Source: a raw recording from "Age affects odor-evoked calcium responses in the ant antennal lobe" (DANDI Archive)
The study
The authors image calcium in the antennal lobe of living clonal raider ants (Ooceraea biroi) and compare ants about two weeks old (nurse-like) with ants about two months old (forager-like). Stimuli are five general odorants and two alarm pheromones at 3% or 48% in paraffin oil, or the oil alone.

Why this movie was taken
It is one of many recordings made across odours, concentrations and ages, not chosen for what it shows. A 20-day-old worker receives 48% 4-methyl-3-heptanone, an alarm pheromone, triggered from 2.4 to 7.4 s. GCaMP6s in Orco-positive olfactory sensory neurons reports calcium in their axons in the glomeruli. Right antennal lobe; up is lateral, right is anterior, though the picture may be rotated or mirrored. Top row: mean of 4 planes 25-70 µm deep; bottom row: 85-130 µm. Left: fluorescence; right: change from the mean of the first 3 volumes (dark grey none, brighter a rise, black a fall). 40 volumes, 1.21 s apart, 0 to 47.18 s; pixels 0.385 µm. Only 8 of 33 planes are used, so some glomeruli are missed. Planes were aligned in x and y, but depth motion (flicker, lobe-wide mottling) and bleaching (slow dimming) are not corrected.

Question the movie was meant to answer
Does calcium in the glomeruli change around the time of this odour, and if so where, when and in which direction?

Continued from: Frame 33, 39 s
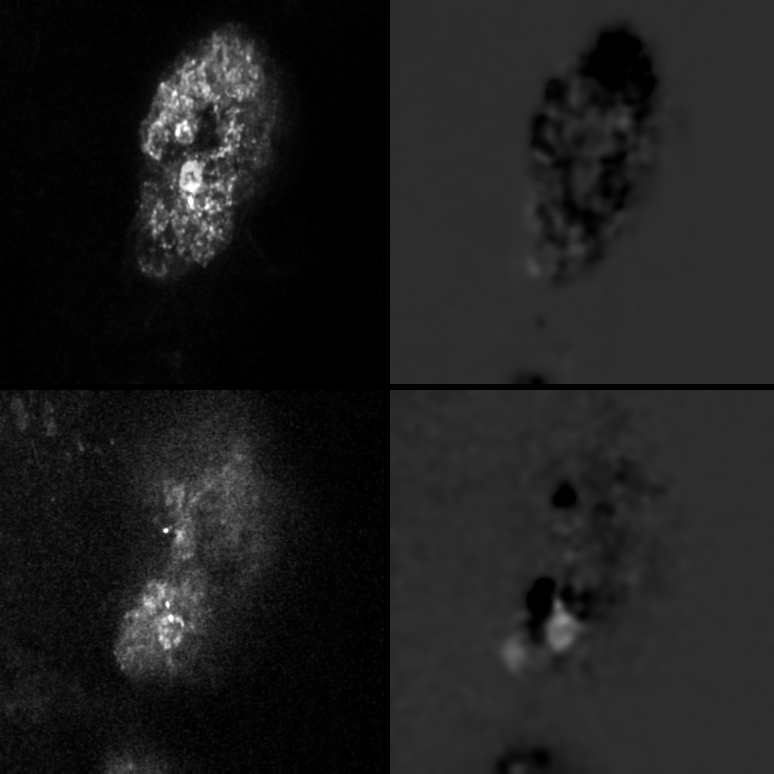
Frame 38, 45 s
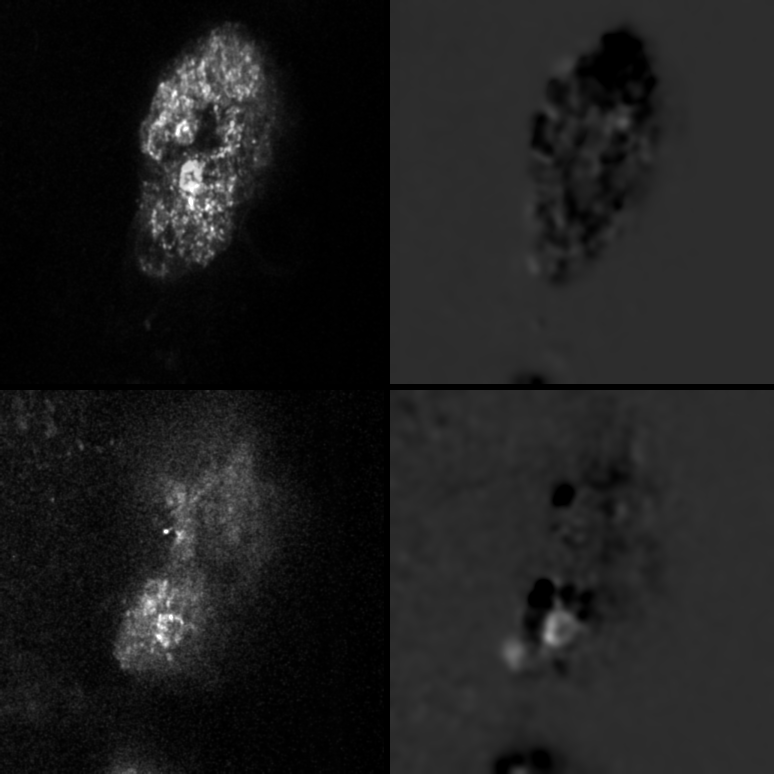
The sensory axons of the deep medial glomerulus still hold signal above baseline about 37 s after the trigger ended, so recovery remains incomplete within this recording. The fall is not steady: the rise weakens until about 42 s, then partly returns as a hollow ring, brightest along its posterior rim, by 44.8 s. The posterior rise dips and recovers with it, so the shared decline I read at 38.7 s as possible recovery of both glomeruli is now better explained, at least in part, by small shifts in depth.

A second burst of firing in both sets of axons is possible, but the neighbouring glomerulus's loss also shrinks and changes outline, which favours movement. The ring's reappearance also fits a changed section through rim-concentrated terminals. Superficial axons keep their broad losses at the lateral-anterior end, with only shifting mottling, and offer no new odour response. Lingering pheromone or slow calcium clearance could still sustain the main signal, but residual depth offset may contribute to it.

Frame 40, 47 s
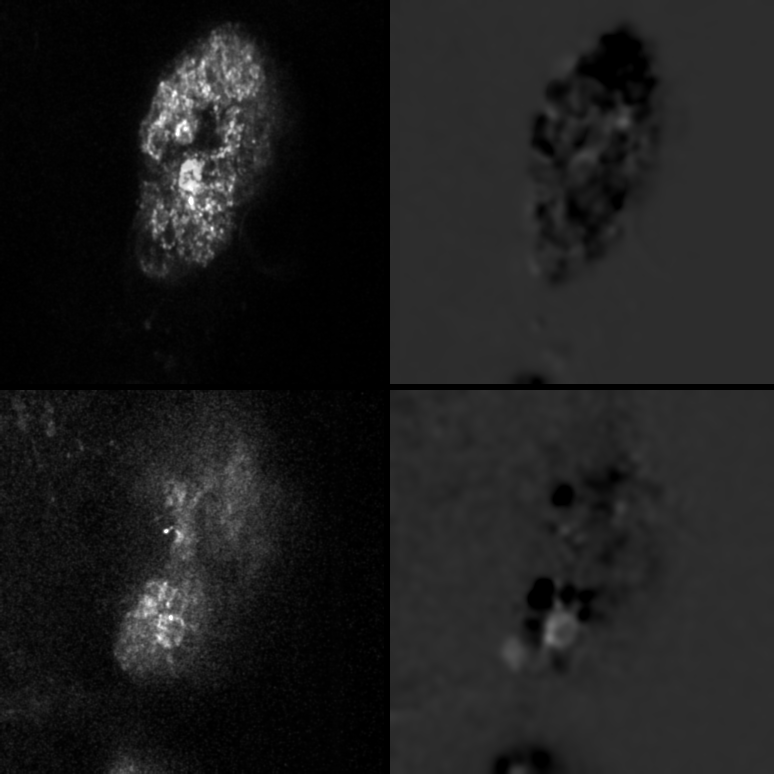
The sensory axons of the deep medial glomerulus end the recording with signal about a quarter above baseline, almost 40 s after the trigger ended, so full recovery is never seen. Their rise weakens slightly over these last volumes while the ring of terminals stays intact in raw fluorescence, and the posterior rise fades with it. This shared dip is similar to the one around 42 s, so small depth shifts may contribute as much as falling calcium. Superficial axons show no new discrete rise.

Overall, the best-supported answer is a calcium increase in one deep medial glomerulus, starting within about 2.4 s of the trigger, before the large movement, then climbing to about twice its resting signal by 11 to 13 s and declining slowly. In another recording from this ant the same pheromone raises the same glomerulus with the same onset and a slow decline, without a lurch, whereas propionic acid does not raise it, so the response is reproducible and not a general effect of odour delivery. The posterior glomerulus is a probable second responder, and the two anterior-lateral sites are possible ones. A few responding sites would still be sparse, fitting earlier work in this species. None of the decreases can be assigned to inhibition. Lingering pheromone probably explains part of the long tail, but comparison with oil alone would still be needed.

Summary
Orco-positive sensory neurons carry odour signals from the antenna to antennal-lobe glomeruli. In insects generally, axons sharing a receptor converge on one glomerulus, so an odour that opens few receptor types should raise calcium in few glomeruli. Here, axons of one deep medial glomerulus began gaining calcium between 3.6 and 4.8 s, 1.2 to 2.4 s after the trigger. The rise was steep until about 6 s, then slower, reaching about twice the resting signal by 11 to 13 s, beyond the trigger's end at 7.4 s. The deep brain shifted slightly by 15.7 s and lurched by 16.9 s, taking the glomerulus out of view. Deep planes were largely back by 18.1 s and the full ring by 19.4 s, with calcium still about 80% above rest. The signal then weakened slowly and unevenly, to about half its peak near 30 s and a quarter above baseline at 47 s. A dim, glomerulus-sized patch posterior to it rose even more in proportion, to about 150%, and faded later; two anterior-lateral patches rose and were near rest by about 33 s. A superficial patch at the lateral-posterior edge also brightened, but movement could explain it.

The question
Largely yes. Calcium very probably rises in one deep medial glomerulus around the odour. The 0 s frame shows its faint resting ring; the 4.8 s volume shows onset, before the large movement, and 13 s shows the strong rise. The frames at 19, 33 and 47 s show persistence and incomplete recovery, with amplitudes less certain after the lurch. The same pheromone raised the same glomerulus with the same onset in a second recording from this ant, and propionic acid did not. The posterior site repeated too, so it is a probable second responder; the anterior-lateral sites also rose again, within a broad deep brightening that makes them less certain. In two other ants given this pheromone, one showed only small changes and one moved at the trigger, so the pattern is not shown to be general. No decrease can be assigned to inhibition: the superficial lateral-anterior end darkens before the odour, and the neighbouring glomerulus dims with propionic acid as well but not during the repeat response. There is no oil control, and unsampled planes may hide other responders.

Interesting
1. The main glomerulus stays raised almost 40 s after the trigger ends. Its neurons might keep signalling alarm after a brief exposure, or pheromone might simply linger. I am fairly sure of the persistence, because the second pheromone recording shows a similarly slow decline without a lurch, but unsure of the cause. Measuring odour at the antenna, lowering the dose and recording antennal spikes would separate these.

2. The posterior site keeps rising until about 14 s and is still near its peak at 33 s, when the main glomerulus has lost almost half its rise and the anterior-lateral sites are near rest. Receptors of different sensitivity could follow the same fading odour for different times, but depth drift could distort each site differently, so confidence is moderate. Full-depth registration with a calcium-insensitive marker and a dose series would test this.

3. The brain lurches about 8 to 9.5 s after the trigger ends. An alarm-induced motor response is possible but not favoured: the repeat pheromone recording has no lurch, and propionic acid in the same ant is followed by a very similar one at about 34 s. Spontaneous gut or muscle movement is likelier. Filming the body and comparing movement timing across many pheromone, general-odorant and oil trials would test it.

